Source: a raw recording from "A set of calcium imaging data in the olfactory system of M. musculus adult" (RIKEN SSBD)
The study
In vivo two-photon GCaMP imaging of the adult mouse olfactory system, from sensory neurons to mitral/tufted (M/T) cells, comparing activity during nasal airflow (natural breathing, artificial sniffing or continuous flow) and during odors at several dilutions.

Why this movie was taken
It is one trial of a series pairing valeraldehyde or benzaldehyde with continuous or periodic airflow. Here the label indicates valeraldehyde 1:100 with continuous airflow instead of sniff pulses; the odor itself may be pulsed. Two recordings share this caption. The signal is GCaMP (variant not recorded; brighter when calcium rises) in the olfactory bulb, inferred to be M/T dendrites in glomeruli. Both panels show the same 509 x 24 µm strip, 0.66 µm per displayed pixel. Top: gray fluorescence, fixed contrast, lightly smoothed. Bottom: dF/F against the 47-52 s mean, 4 µm blur: black no change, red +30%, yellow +80%, white +150% or more, blue -25%, cyan -50%. The 207 frames, 0.106 s apart, each average 3 scans and cover 47.0-68.8 s of a 76 s recording. Odor onset near 54 s is only inferred from other trials; offset is unknown. No breathing trace, motion or bleaching correction; detector offset not subtracted.

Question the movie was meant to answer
Does fluorescence along the strip change around the presumed odor time under continuous airflow, and if so where, when and in which direction?

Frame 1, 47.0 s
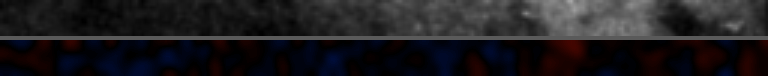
Odor molecules carried in by nasal airflow bind receptors on olfactory sensory neurons, and all neurons expressing the same receptor send their axons to the same few glomeruli in the olfactory bulb. There they release glutamate onto the tufted dendrites of mitral and tufted cells, while periglomerular and short-axon interneurons restrain both the terminals and the dendrites. GCaMP, probably in those M/T dendrites, brightens as calcium enters during depolarization and spiking. Sensory neurons also respond to the mechanical force of airflow, so in other work each sniff imposes a rhythm on the bulb. Continuous flow removes that pulsing and tests how valeraldehyde is represented without it, whether by excitation, suppression or both.

The bulb is now in its pre-odor state, about 7 s before the presumed onset. Resting fluorescence is uneven: a bright patch with fine puncta, probably the dendritic tuft of one or more glomeruli, borders a dark gap that could be a vessel or unlabelled tissue, and the opposite end of the strip is dim, with little indicator or out of focus. Deviations from baseline are weak, patchy and of both signs. The slight rise in the bright patch could be spontaneous activity, but one frame cannot separate that from noise or small movement.

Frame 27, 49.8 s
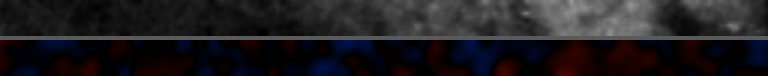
The bulb stays in its pre-odor state, with no sustained calcium rise or fall anywhere along the strip. The bright tuft makes the largest swing, a dip of about 9% at 47.6 s that is gone within 0.2 s, while the moderately bright tissue beside it sinks by only 3-4% at 48.4-48.5 s and is back by about 49.1 s. The two do not move together. M/T cells do fire spontaneously, and in other work basal glomerular activity is driven partly by spontaneous and airflow-evoked sensory neuron spiking [PMC13116878], so a tuft with more ongoing drive could fluctuate more than its neighbours. Noise and small movement in depth remain possible, although the tissue holds its sideways position to within about 0.2 µm.

The tuft's rise at 49.8 s is about 3% and was not maintained, so it is not a response. These frames also help define the baseline, so they mainly show how large a change must be, and how long it must last, to count as an odor response.

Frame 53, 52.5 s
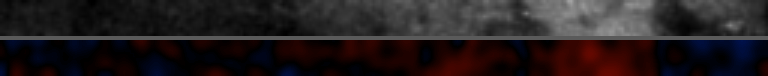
The bulb is still in its pre-odor state, and its glomeruli fluctuate weakly and mostly independently. The moderately bright tissue rises about 5% at 50.2-50.4 s while the tuft moves only 2-3%; the tuft then rises 6-7% at 50.8 and 51.5 s, drops about 7% by 51.8 s, and is up 7% again at 52.5 s. Each excursion is brief, so the current one is not yet a response. The tuft remains the most restless glomerulus, perhaps because its M/T dendrites carry more ongoing drive.

No rhythm is evident under the continuous flow. That agrees with work in rats, where continuous odorless airflow did not impose a slow bulbar rhythm while pulsed airflow did [PMC3027679]. Tissue beyond the dark gap does not mirror the tuft consistently, so these frames give no evidence for lateral inhibition. The bright punctum in the neighbouring tissue stays visible through the swings, so depth movement is possible but not shown. An odor response would have to outlast these fluctuations.

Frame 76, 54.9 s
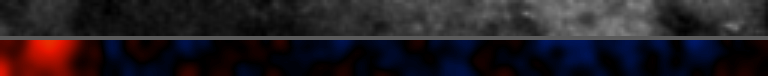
Dendrites at the dim end of the strip have just taken up calcium, the first change that clearly exceeds the pre-odor swings. The rise averages about 18%, reaches 35% in places, and appears within a single 0.1 s step, since this tissue was still at baseline at 54.8 s. It stops abruptly about 50 µm from the strip's end; mouse glomeruli have a median effective diameter near 78 µm [PMC12686850], so this is plausibly part of one glomerulus cut by the edge of the field. Valeraldehyde-sensitive sensory axons are probably releasing glutamate onto M/T tufts there, which fits the inferred onset near 54 s plus time for odor to arrive and calcium to build. Movement is a poor explanation because the structures elsewhere stay in place, but persistence still needs checking. This end is therefore not simply indicator-poor or out of focus, as I first suggested; low resting calcium may keep it dim.

The bright tuft dips about 11% at 53.8 s, recovers by 54.0-54.1 s, then sits 6-9% low from 54.5 to 54.8 s. Both falls precede the visible excitation, so they cannot be credited to lateral inhibition from this glomerulus; the tuft fluctuated nearly as much before.

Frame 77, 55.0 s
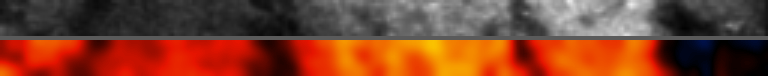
Valeraldehyde has now probably recruited several glomeruli almost together: within about 0.1 s, dendrites along most of the strip take up calcium, averaging about 25-55% above baseline and brightening the raw image. The strongest rise is in the centre of the moderately bright tissue, about 55%, closely followed by the neighbouring bright tuft at 47%. The dim stretch beside the first responder rises about 27%, and that responder itself keeps climbing, from about 18% to 30%. Narrow, less changed bands separate these domains, so they are probably distinct glomeruli with borders between them.

At 1:100, odor may bind many receptor types, and the first glomerulus's lead of one 0.1 s step could reflect higher sensitivity. No front creeps outward from it, so common sensory input fits better than spread between neighbours.

Tissue beyond the dark gap stays near baseline, which argues against a change in laser or detector gain; it may be insensitive or inhibited. Structures keep their places, making movement unlikely, but one frame cannot show persistence.

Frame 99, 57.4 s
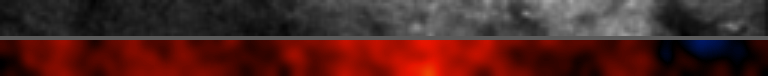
Valeraldehyde's probable response has persisted as a train of shared bursts rather than a plateau. Calcium in the moderately bright glomerular tissue and the neighbouring tuft peaks together four times, near 55.3, 55.8, 56.4 and 57.1 s. The first peak is the largest, averaging about 134% above baseline in the neighbour and 110% in the tuft, and the fourth is 96% and 91%. Troughs at 55.6, 56.1, 56.7 and 57.4 s deepen from 52% to 21% and from 32% to 9%. Structures and borders stay in place, so movement is unlikely.

These M/T dendrites therefore share excitation paced about every 0.6 s, each burst ended by falling sensory input or interneuron inhibition. Odor pulses or residual breathing could set that pace. The fast falls also require an indicator that releases calcium quickly.

The dim stretch peaks with the first burst, at about 74%, then declines to about 13% with only small ripples; the first responder fades from 38% to 11%, perhaps through adaptation or stronger inhibition. Beyond the dark gap, a faint signal rises with each burst, from 11% at the first to 4% at the fourth, and dips 2-3% between the later ones, so it gives no sign of lateral suppression.

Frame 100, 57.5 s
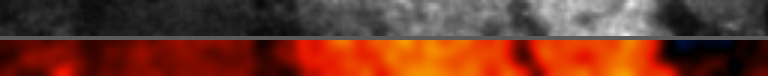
M/T dendrites in the two strongly responding domains are excited again: within about 0.1 s of the 57.4 s trough, calcium doubles from about 20% to 43% above baseline in the moderately bright tissue and climbs from 9% to 43% in the neighbouring tuft. The narrow band between them rises less, from about 10% to 19%, so two glomeruli probably receive common sensory drive rather than passing activity across their border. This upstroke follows the one near 56.9 s by the same 0.6 s as the earlier bursts, so the pacing is holding.

The dim stretch takes part only faintly, but it was already rising from 8% at 57.3 s to 13% at 57.4 s, before its neighbours turned upward. Weak sensory drive that arrives slightly earlier would explain this better than light spilling over from the brighter domains. Beyond the dark gap, the weak dip lifts just as its neighbours rise, the opposite of what simple lateral inhibition predicts.

The edge of the dark gap moves by under 1 µm between these frames, about as much as it varies from frame to frame, so movement can add little to this rebound.

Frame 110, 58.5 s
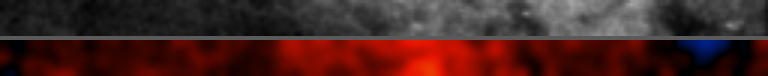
M/T dendrites in the two strongly responding glomeruli keep cycling together, with one burst about every 0.6 s. Their calcium signal peaks near 57.7 s and again at 58.2 s, averaging 80-90% above baseline and up to about 115% locally in the moderately bright tissue, with troughs near 58.0 and 58.5 s that leave the bright tuft about 14% and 8% raised. The second peak matches the first, so excitation now shows little adaptation. Anesthetized mice usually breathe faster, at 2-4 Hz [PMC7378796], and companion trials of the same field used artificial sniffs every 0.6 s, so a timed odor pulse is at least as likely a pacemaker as breathing. No breathing trace can settle it.

The dim stretch follows weakly, swinging between about 8 and 17% and turning about 0.1 s ahead of the others, while the first responder fades from 15% at 57.7 s to 5% by 58.5 s.

Sideways movement locked to the rhythm is negligible, and the punctum beyond the gap brightens and dims independently of the bursts, so real activation explains the peaks. A small patch beyond the gap dips locally by up to about 13% in the 58.5 s trough and recovers in peaks, so shared loss of drive or spillover light fits better than lateral inhibition.

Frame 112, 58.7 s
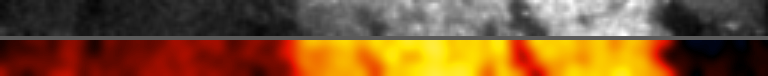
M/T dendrites in the two strongly responding glomeruli are being excited together again, on schedule for the 0.6 s cycle: the last peak was near 58.2-58.3 s, and this surge averages about 70% above baseline by 58.7 s, reaching about 90% in the brightest part of the neighbour. The bright tuft climbs from 8% to 28% by 58.6 s, when its neighbour has risen only from 21% to 28%, then both jump within one frame. Excitation stops sharply at the dim stretch, which rises only to about 16%, with the first responder at 13%, so the bursts probably follow each glomerulus's own receptor input. The dim stretch makes most of its small rise by 58.6 s, one step before the main jump.

Puncta on both sides of the narrow band and beyond the dark gap keep their positions through the rise, so calcium entry explains this upstroke better than movement. The low patch beyond the gap is still down at 58.6 s and nearly back to baseline by 58.7 s, again opposite to simple lateral inhibition. Breathing or pulsed odor could still set the pace; these frames cannot separate them.

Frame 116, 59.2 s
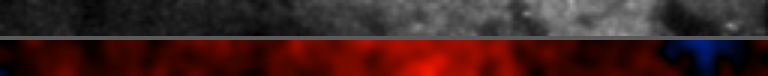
M/T dendrites in the two strongly responding glomeruli complete another burst: calcium peaks together at 58.8-58.9 s, averaging about 87% above baseline in the moderately bright tissue, up to nearly 120% locally, and 83% in the tuft, then drains over the next 0.3 s. The tuft is nearly back to baseline by 59.2 s, while the centre of its neighbour keeps about 23%, so drive probably ends in both at once but calcium lingers where the load was larger. Puncta in the narrow band and beyond the gap hold their places through the fall, so calcium clearance explains it better than movement, despite its speed for GCaMP.

The peak follows the last by 0.6 s, so the cycle is regular. The dim stretch fades first, to 4% by 59.1 s, and is already rising again at 59.2 s while its neighbours still fall, so it runs about a frame ahead of them. Beyond the gap, the patch sits at or just above baseline during the peak and drops about 5% below it by 59.2 s; delayed inhibition is possible, though spillover light from active neighbours could mask suppression during peaks.

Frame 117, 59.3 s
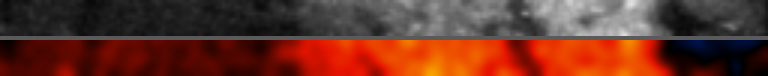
M/T dendrites in the strongly responding domains are re-excited before the last burst has fully drained. Within about 0.1 s, calcium in the tuft climbs from about 6% to 42% above baseline, and its neighbour goes from 17% to 38%, with about 50% at its brightest. This upstroke follows the one at 58.7 s by about 0.6 s, so the drive remains repetitive five seconds after the presumed onset. The simultaneous start again suggests shared, timed sensory input.

The dim stretch and first responder reach only about 10%, so this burst is strongly unequal along the bulb, although the dim stretch began climbing a frame earlier. The moderately bright tissue, which I treated as one glomerulus, spans about 140 µm and shows a faint, less responsive seam. Mouse glomeruli have a median effective diameter near 78 µm [PMC12686850], so it may well hold two that share timing.

Beyond the gap, the low patch recovers as its neighbours rise. This repeated pairing favours spillover light over delayed inhibition.

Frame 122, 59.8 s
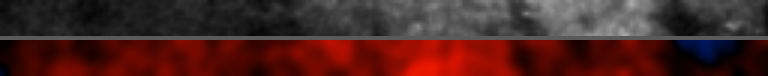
M/T dendrites in the strongly responding glomeruli complete another shared burst. Calcium holds near 80% above baseline at 59.4-59.5 s, up to about 105% in the neighbour's brightest part, then empties quickly, leaving about 10% in the tuft and 20-25% in its neighbour by 59.7-59.8 s. This peak comes 0.6 s after the last and is about as high in the tuft, so the drive stays repetitive with little further adaptation. The neighbour again drains less completely, probably because residual calcium or weak input persists there.

The dim stretch rises only to about 14%, nears baseline at 59.6-59.7 s while the stronger domains are still raised, and then climbs back to 11% at 59.8 s while they are still low. It therefore follows the same pace with weak, briefer excitation and a small lead, which spillover from its slower neighbours would not produce.

Beyond the gap, the patch is just above baseline during the peak and slightly low afterward, repeating the earlier pairing. The punctum in the narrow band keeps nearly constant brightness and is merely outshone at the peak, so it gives no sign of movement. The seam I proposed does not cross the whole strip, so two glomeruli there remain unproven.

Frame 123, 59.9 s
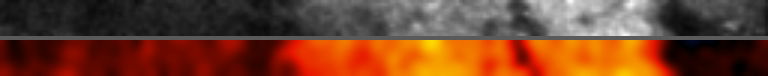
M/T dendrites in the strongly responding glomeruli fire off another shared burst. Within about 0.1 s, calcium in the tuft goes from roughly 10% to 55% above baseline, and its neighbour from 20% to about 48%, ranging from 37% near its edge to 65% at its brightest. Upstrokes at about 58.7, 59.3 and 59.9 s are evenly spaced by 0.6 s, and those at 56.9 and 57.5 s fit the same interval. Such regularity points to an external pacemaker, either breathing or odor pulses, acting on the sensory axons of both glomeruli.

The dim stretch is at about 14%, most of its small rise having come one step earlier, at 59.8 s, before its neighbours moved. Its weak but leading pulse fits a separate glomerulus with its own receptor input, and the sharp border argues against a global gain change. Beyond the gap, the low patch returns to baseline, again in phase with its neighbours. Puncta keep their positions and the narrow-band punctum keeps its brightness while the tissue around it brightens, so calcium entry explains this jump without rhythmic movement.

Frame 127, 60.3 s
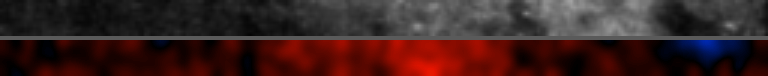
M/T dendrites in the strongly responding glomeruli complete another shared burst. Calcium peaks at 60.0 s, about 87% above baseline in the tuft and 81% on average in its neighbour, where the brightest part exceeds 100%. It is about as strong as the bursts at 58.9 and 59.4-59.5 s, so six seconds after presumed onset the drive shows little further adaptation. The tuft starts down first, at 60.1 s, and is nearly at baseline by 60.3 s, while its neighbour still holds about 17%.

The tuft loses about a quarter of its rise in the first step, over 40% in the next and a quarter in the last. An indicator simply releasing calcium would lose a steadier fraction of what remains, so drive probably tapers first, and something then also pulls the signal down, perhaps interneuron inhibition. The patch beyond the gap falls with it, locally to about 15% below baseline as the tuft empties, while its punctum holds position, arguing against sideways movement; a small depth shift cannot be excluded. The dim stretch fades from about 13% to 3% by 60.2 s and has begun to turn up by 60.3 s, ahead of the tuft.

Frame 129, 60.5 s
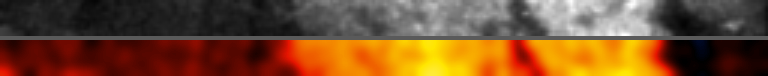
M/T dendrites in the strongly responding glomeruli are re-excited about 0.6 s after the upstroke at 59.9 s, so the paced drive continues more than six seconds after presumed onset. The rise takes two steps: the tuft goes from 5% to 24% at 60.4 s and 66% at 60.5 s, while the neighbour's centre climbs from 23% to 32%, then 75%. The neighbour's edge beside the dim stretch hardly moves until the second step, then jumps to about 47%. The tuft also began early at 58.6 s and fell first at 60.1 s, so it may run slightly ahead in each cycle, through faster or more sensitive sensory input.

The dim stretch is earlier still: its whole small rise, from about 5% to 12%, is complete at 60.4 s and it adds nothing afterward, which keeps the border sharp and marks it as a separate responder. Beyond the gap, the patch stays low at 60.4 s although the tuft is already rising, and reaches baseline at 60.5 s. Spillover light remains likelier than lateral inhibition. Puncta hold position and brightness, so there is no sign that movement adds to the burst.

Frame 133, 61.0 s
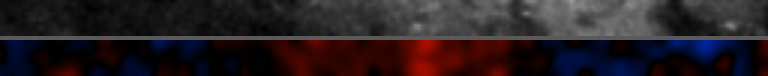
M/T dendrites in the strongly responding glomeruli finish another shared burst and empty further than after recent ones. Calcium peaks at 60.6-60.7 s, about 82% above baseline in the tuft and 78% on average in its neighbour, up to about 105% locally, so burst strength is preserved. Both fall by 60.8 s, so any lead of the tuft is shorter than one 0.1 s step. By 61.0 s the tuft sits about 4% below its pre-odor level, while its neighbour keeps about 10%.

The tuft loses similar absolute amounts in the first two steps, again unlike passive indicator decay, so drive probably tapers while calcium clears. The undershoot could reflect interneuron inhibition after the burst. However, the dim stretch and first responder also reach baseline or just below, and the patch beyond the gap falls locally to about 15% below, so a shared depth shift is not excluded. The punctum there neither moves nor changes much in brightness, which makes a large shift unlikely. The dim stretch is the telling one: in earlier cycles it had begun to rise again by this point in the trough, and now it has not. One trough cannot show whether the odor is ending.

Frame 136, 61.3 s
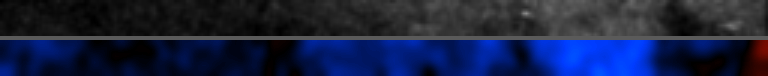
The paced excitation has failed to return: an upstroke was due near 61.1 s, but M/T dendrites in both strongly responding glomeruli keep losing calcium and fall below their pre-odor level. The tuft sinks progressively, from just under baseline to about 15% below at 61.1 s and 25% below at 61.3 s, while its neighbour goes from slightly raised to about 11% below. Ten bursts spaced 0.6 s apart add up to six seconds of drive, so a timed valeraldehyde delivery has probably stopped, though a missed breath or a longer cycle is possible.

Fluorescence below baseline suggests that resting calcium was partly sustained by ongoing activity, now silenced by interneuron inhibition or reduced sensory input after adaptation. In other work, suppressed M/T calcium was nearly always matched by reduced glutamate release onto the same glomerulus [PMC8059884], which favours reduced input.

Bleaching or a shared depth shift explains the undershoot poorly: the loss is fast and strongest in the tuft, while the dim stretch falls only about 3% and the far end beyond the gap rises slightly. The first responder drops about 7%. Puncta stay in place, and the one in the neighbour simply dims along with its tissue.

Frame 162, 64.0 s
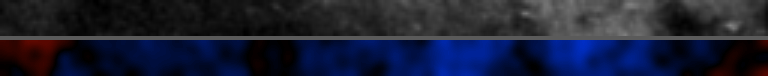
The M/T dendrites have settled into a post-burst suppression that is now slowly lifting. No burst appears through 64.0 s, more than four cycles after the one due near 61.1 s, so a missed breath or a longer cycle is no longer plausible; valeraldehyde has probably gone. The tuft stays about 22-28% below its pre-odor level until about 62.3 s, then recovers to roughly 14% below by 64.0 s. Its borders and the dark gap hold steady, so a passing movement cannot easily explain this.

Falling within a few tenths of a second but recovering over seconds suits lingering interneuron inhibition, or sensory terminals regaining tonic, airflow-driven release after adaptation. Recovery also argues against bleaching in the tuft. The neighbour remains about 10-15% low and the dim stretch 5-8%, where bleaching may contribute. The first responder, too, was driven down, by 8-10% at 61.4-62.1 s, but it is back at baseline by about 63.2 s and stays there apart from a one-frame flicker at 64.0 s. The glomeruli therefore recover at different speeds, which points to local causes rather than one shared shift.

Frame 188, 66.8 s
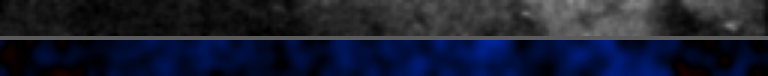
The glomerular suppression has almost lifted, and what remains looks shared rather than local. M/T dendrites in the bright tuft recover from about 10-15% below their pre-odor level to roughly 5-10% below, touching baseline briefly near 66.7 s. That leaves them about as low as the neighbour and dim stretch, so the tuft's extra inhibition or loss of tonic sensory drive has probably worn off over about five seconds. The remaining deficit could be bleaching, slight depth drift or lingering mild suppression. Tissue beyond the gap stays around baseline, which argues against uniform bleaching.

No paced burst returns. In companion trials with artificial sniffs every 0.6 s, the same tuft pulses at that rate even before odor, so it is sensitive to airflow as well as odor. Its silence here means the nasal flow is not pulsing now, and that the earlier 0.6 s rhythm needed odor. Pulsed odor therefore explains the bursts more simply than residual breathing.

The first responder stays at its pre-odor level throughout, so it completed its recovery while the larger glomeruli were still low.

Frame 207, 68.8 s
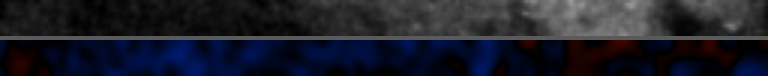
The bulb is back to weak, pre-odor-like fluctuations, with no paced burst in the nearly eight seconds since one was due at 61.1 s. M/T dendrites in the bright tuft hover from near baseline to about 10% below it until 68.2 s, touch baseline at 68.4 s and are level with it or slightly above in places at 68.8 s. That last rise is no larger than the pre-odor flicker. Still, the tuft can reach its old level, so its earlier suppression was reversible and not bleaching.

The neighbour and dim stretch stay about 3-6% low, from bleaching, drift or residual inhibition. Overall, under continuous airflow, probable valeraldehyde exposure evoked ten bursts 0.6 s apart, strongest in two neighbouring domains and faint but slightly earlier in the dim stretch, then a slower rebound suppression. A repeat trial with the same label reproduced all of this. The rhythm appears only with odor when flow is continuous, and its period equals the artificial sniff interval of the companion trials, so odor pulses are the likeliest pacemaker. Without breathing and valve records, that remains an inference.

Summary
Sensory axons carrying the same receptor converge on a glomerulus and excite mitral/tufted (M/T) dendrites, while local interneurons restrain both. GCaMP, probably in those dendrites, showed only weak, non-rhythmic fluctuations from 47.0 to 54.8 s, largest in the bright tuft. Calcium then rose about 18% at the dim end of the strip at 54.9 s and 25-55% along most of it at 55.0 s, so valeraldehyde probably recruited several glomeruli through common sensory input. Two neighbouring domains, the bright tuft and the tissue beside it, peaked at 55.3 s at roughly 110% and 134% above baseline. They burst together ten times, every 0.6 s, until 60.7 s, with peaks settling at about 65-90%. The dim stretch rose to 74% in the first burst, then fell to faint pulses that ran slightly ahead of its neighbours; the first responder also weakened early. From 61.1 s bursts stopped and the tuft fell about 25% below its pre-odor level, then recovered mostly by 66.8 s and touched baseline by 68.8 s. Sideways movement was under about 0.5 µm and not locked to the bursts, so it cannot explain the response, although depth movement was not measured.

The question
Partly answered. Fluorescence clearly changes near the presumed odor time: it increases from 54.9-55.0 s along most of the strip, most strongly in the two neighbouring domains, and stays elevated in bursts until about 60.9 s. Compare 47.0 s with 59.4 and 60.5 s, where the dim stretch responds weakly; 57.4 s shows a trough between bursts. Tissue beyond the dark gap follows the bursts only faintly, dipping a few percent in troughs and up to about 15% in one small patch. This fits spillover light more easily than odor-evoked suppression, which is unproven there. A decrease follows at 61.1-62.3 s, strongest in the tuft, and is largely gone at 68.8 s. A repeat with the same label gave the same sequence, and benzaldehyde with continuous flow in the same field gave a different pattern, with only weak responses in the tuft, so the response depends on the odor. Without valve or breathing records, or a no-odor trial, its timing cannot be tied exactly to delivery.

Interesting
First, bursts recur every 0.6 s despite continuous airflow. None of the four continuous-flow trials examined is rhythmic before odor, whereas periodic-flow trials of the same field pulse at 0.6 s before odor. In rats, too, continuous odorless flow imposes no slow bulbar rhythm [PMC3027679], and M/T cells can follow odor pulses well beyond this rate [PMC9145232]. Odor pulses are therefore the likeliest pacemaker; residual breathing would have to match 0.6 s by chance. Record respiration, valve state and odor concentration to confirm.

Second, the dim stretch responds strongly once, then pulses faintly about 0.06-0.08 s ahead of the tuft, in this trial and its repeat. Spillover light cannot explain a lead, so it is probably a separate glomerulus with fast adaptation, stronger presynaptic inhibition or different receptor affinity. Unsubtracted detector offset would understate its changes. Test a dilution series, image sensory terminals alongside M/T dendrites, and block GABA-B receptors.

Third, the tuft undershoots after the last burst and recovers over about five seconds, while the first responder recovers in about two. The repeat trial shows both, and after benzaldehyde with continuous flow the tuft hardly undershoots, so I am fairly confident it is biological and glomerulus-specific. Lingering inhibition or reduced tonic sensory release could silence ongoing activity; in other work M/T suppression was nearly always matched by reduced glutamate input [PMC8059884]. Combine glutamate imaging with depth tracking, no-odor trials and interneuron silencing.

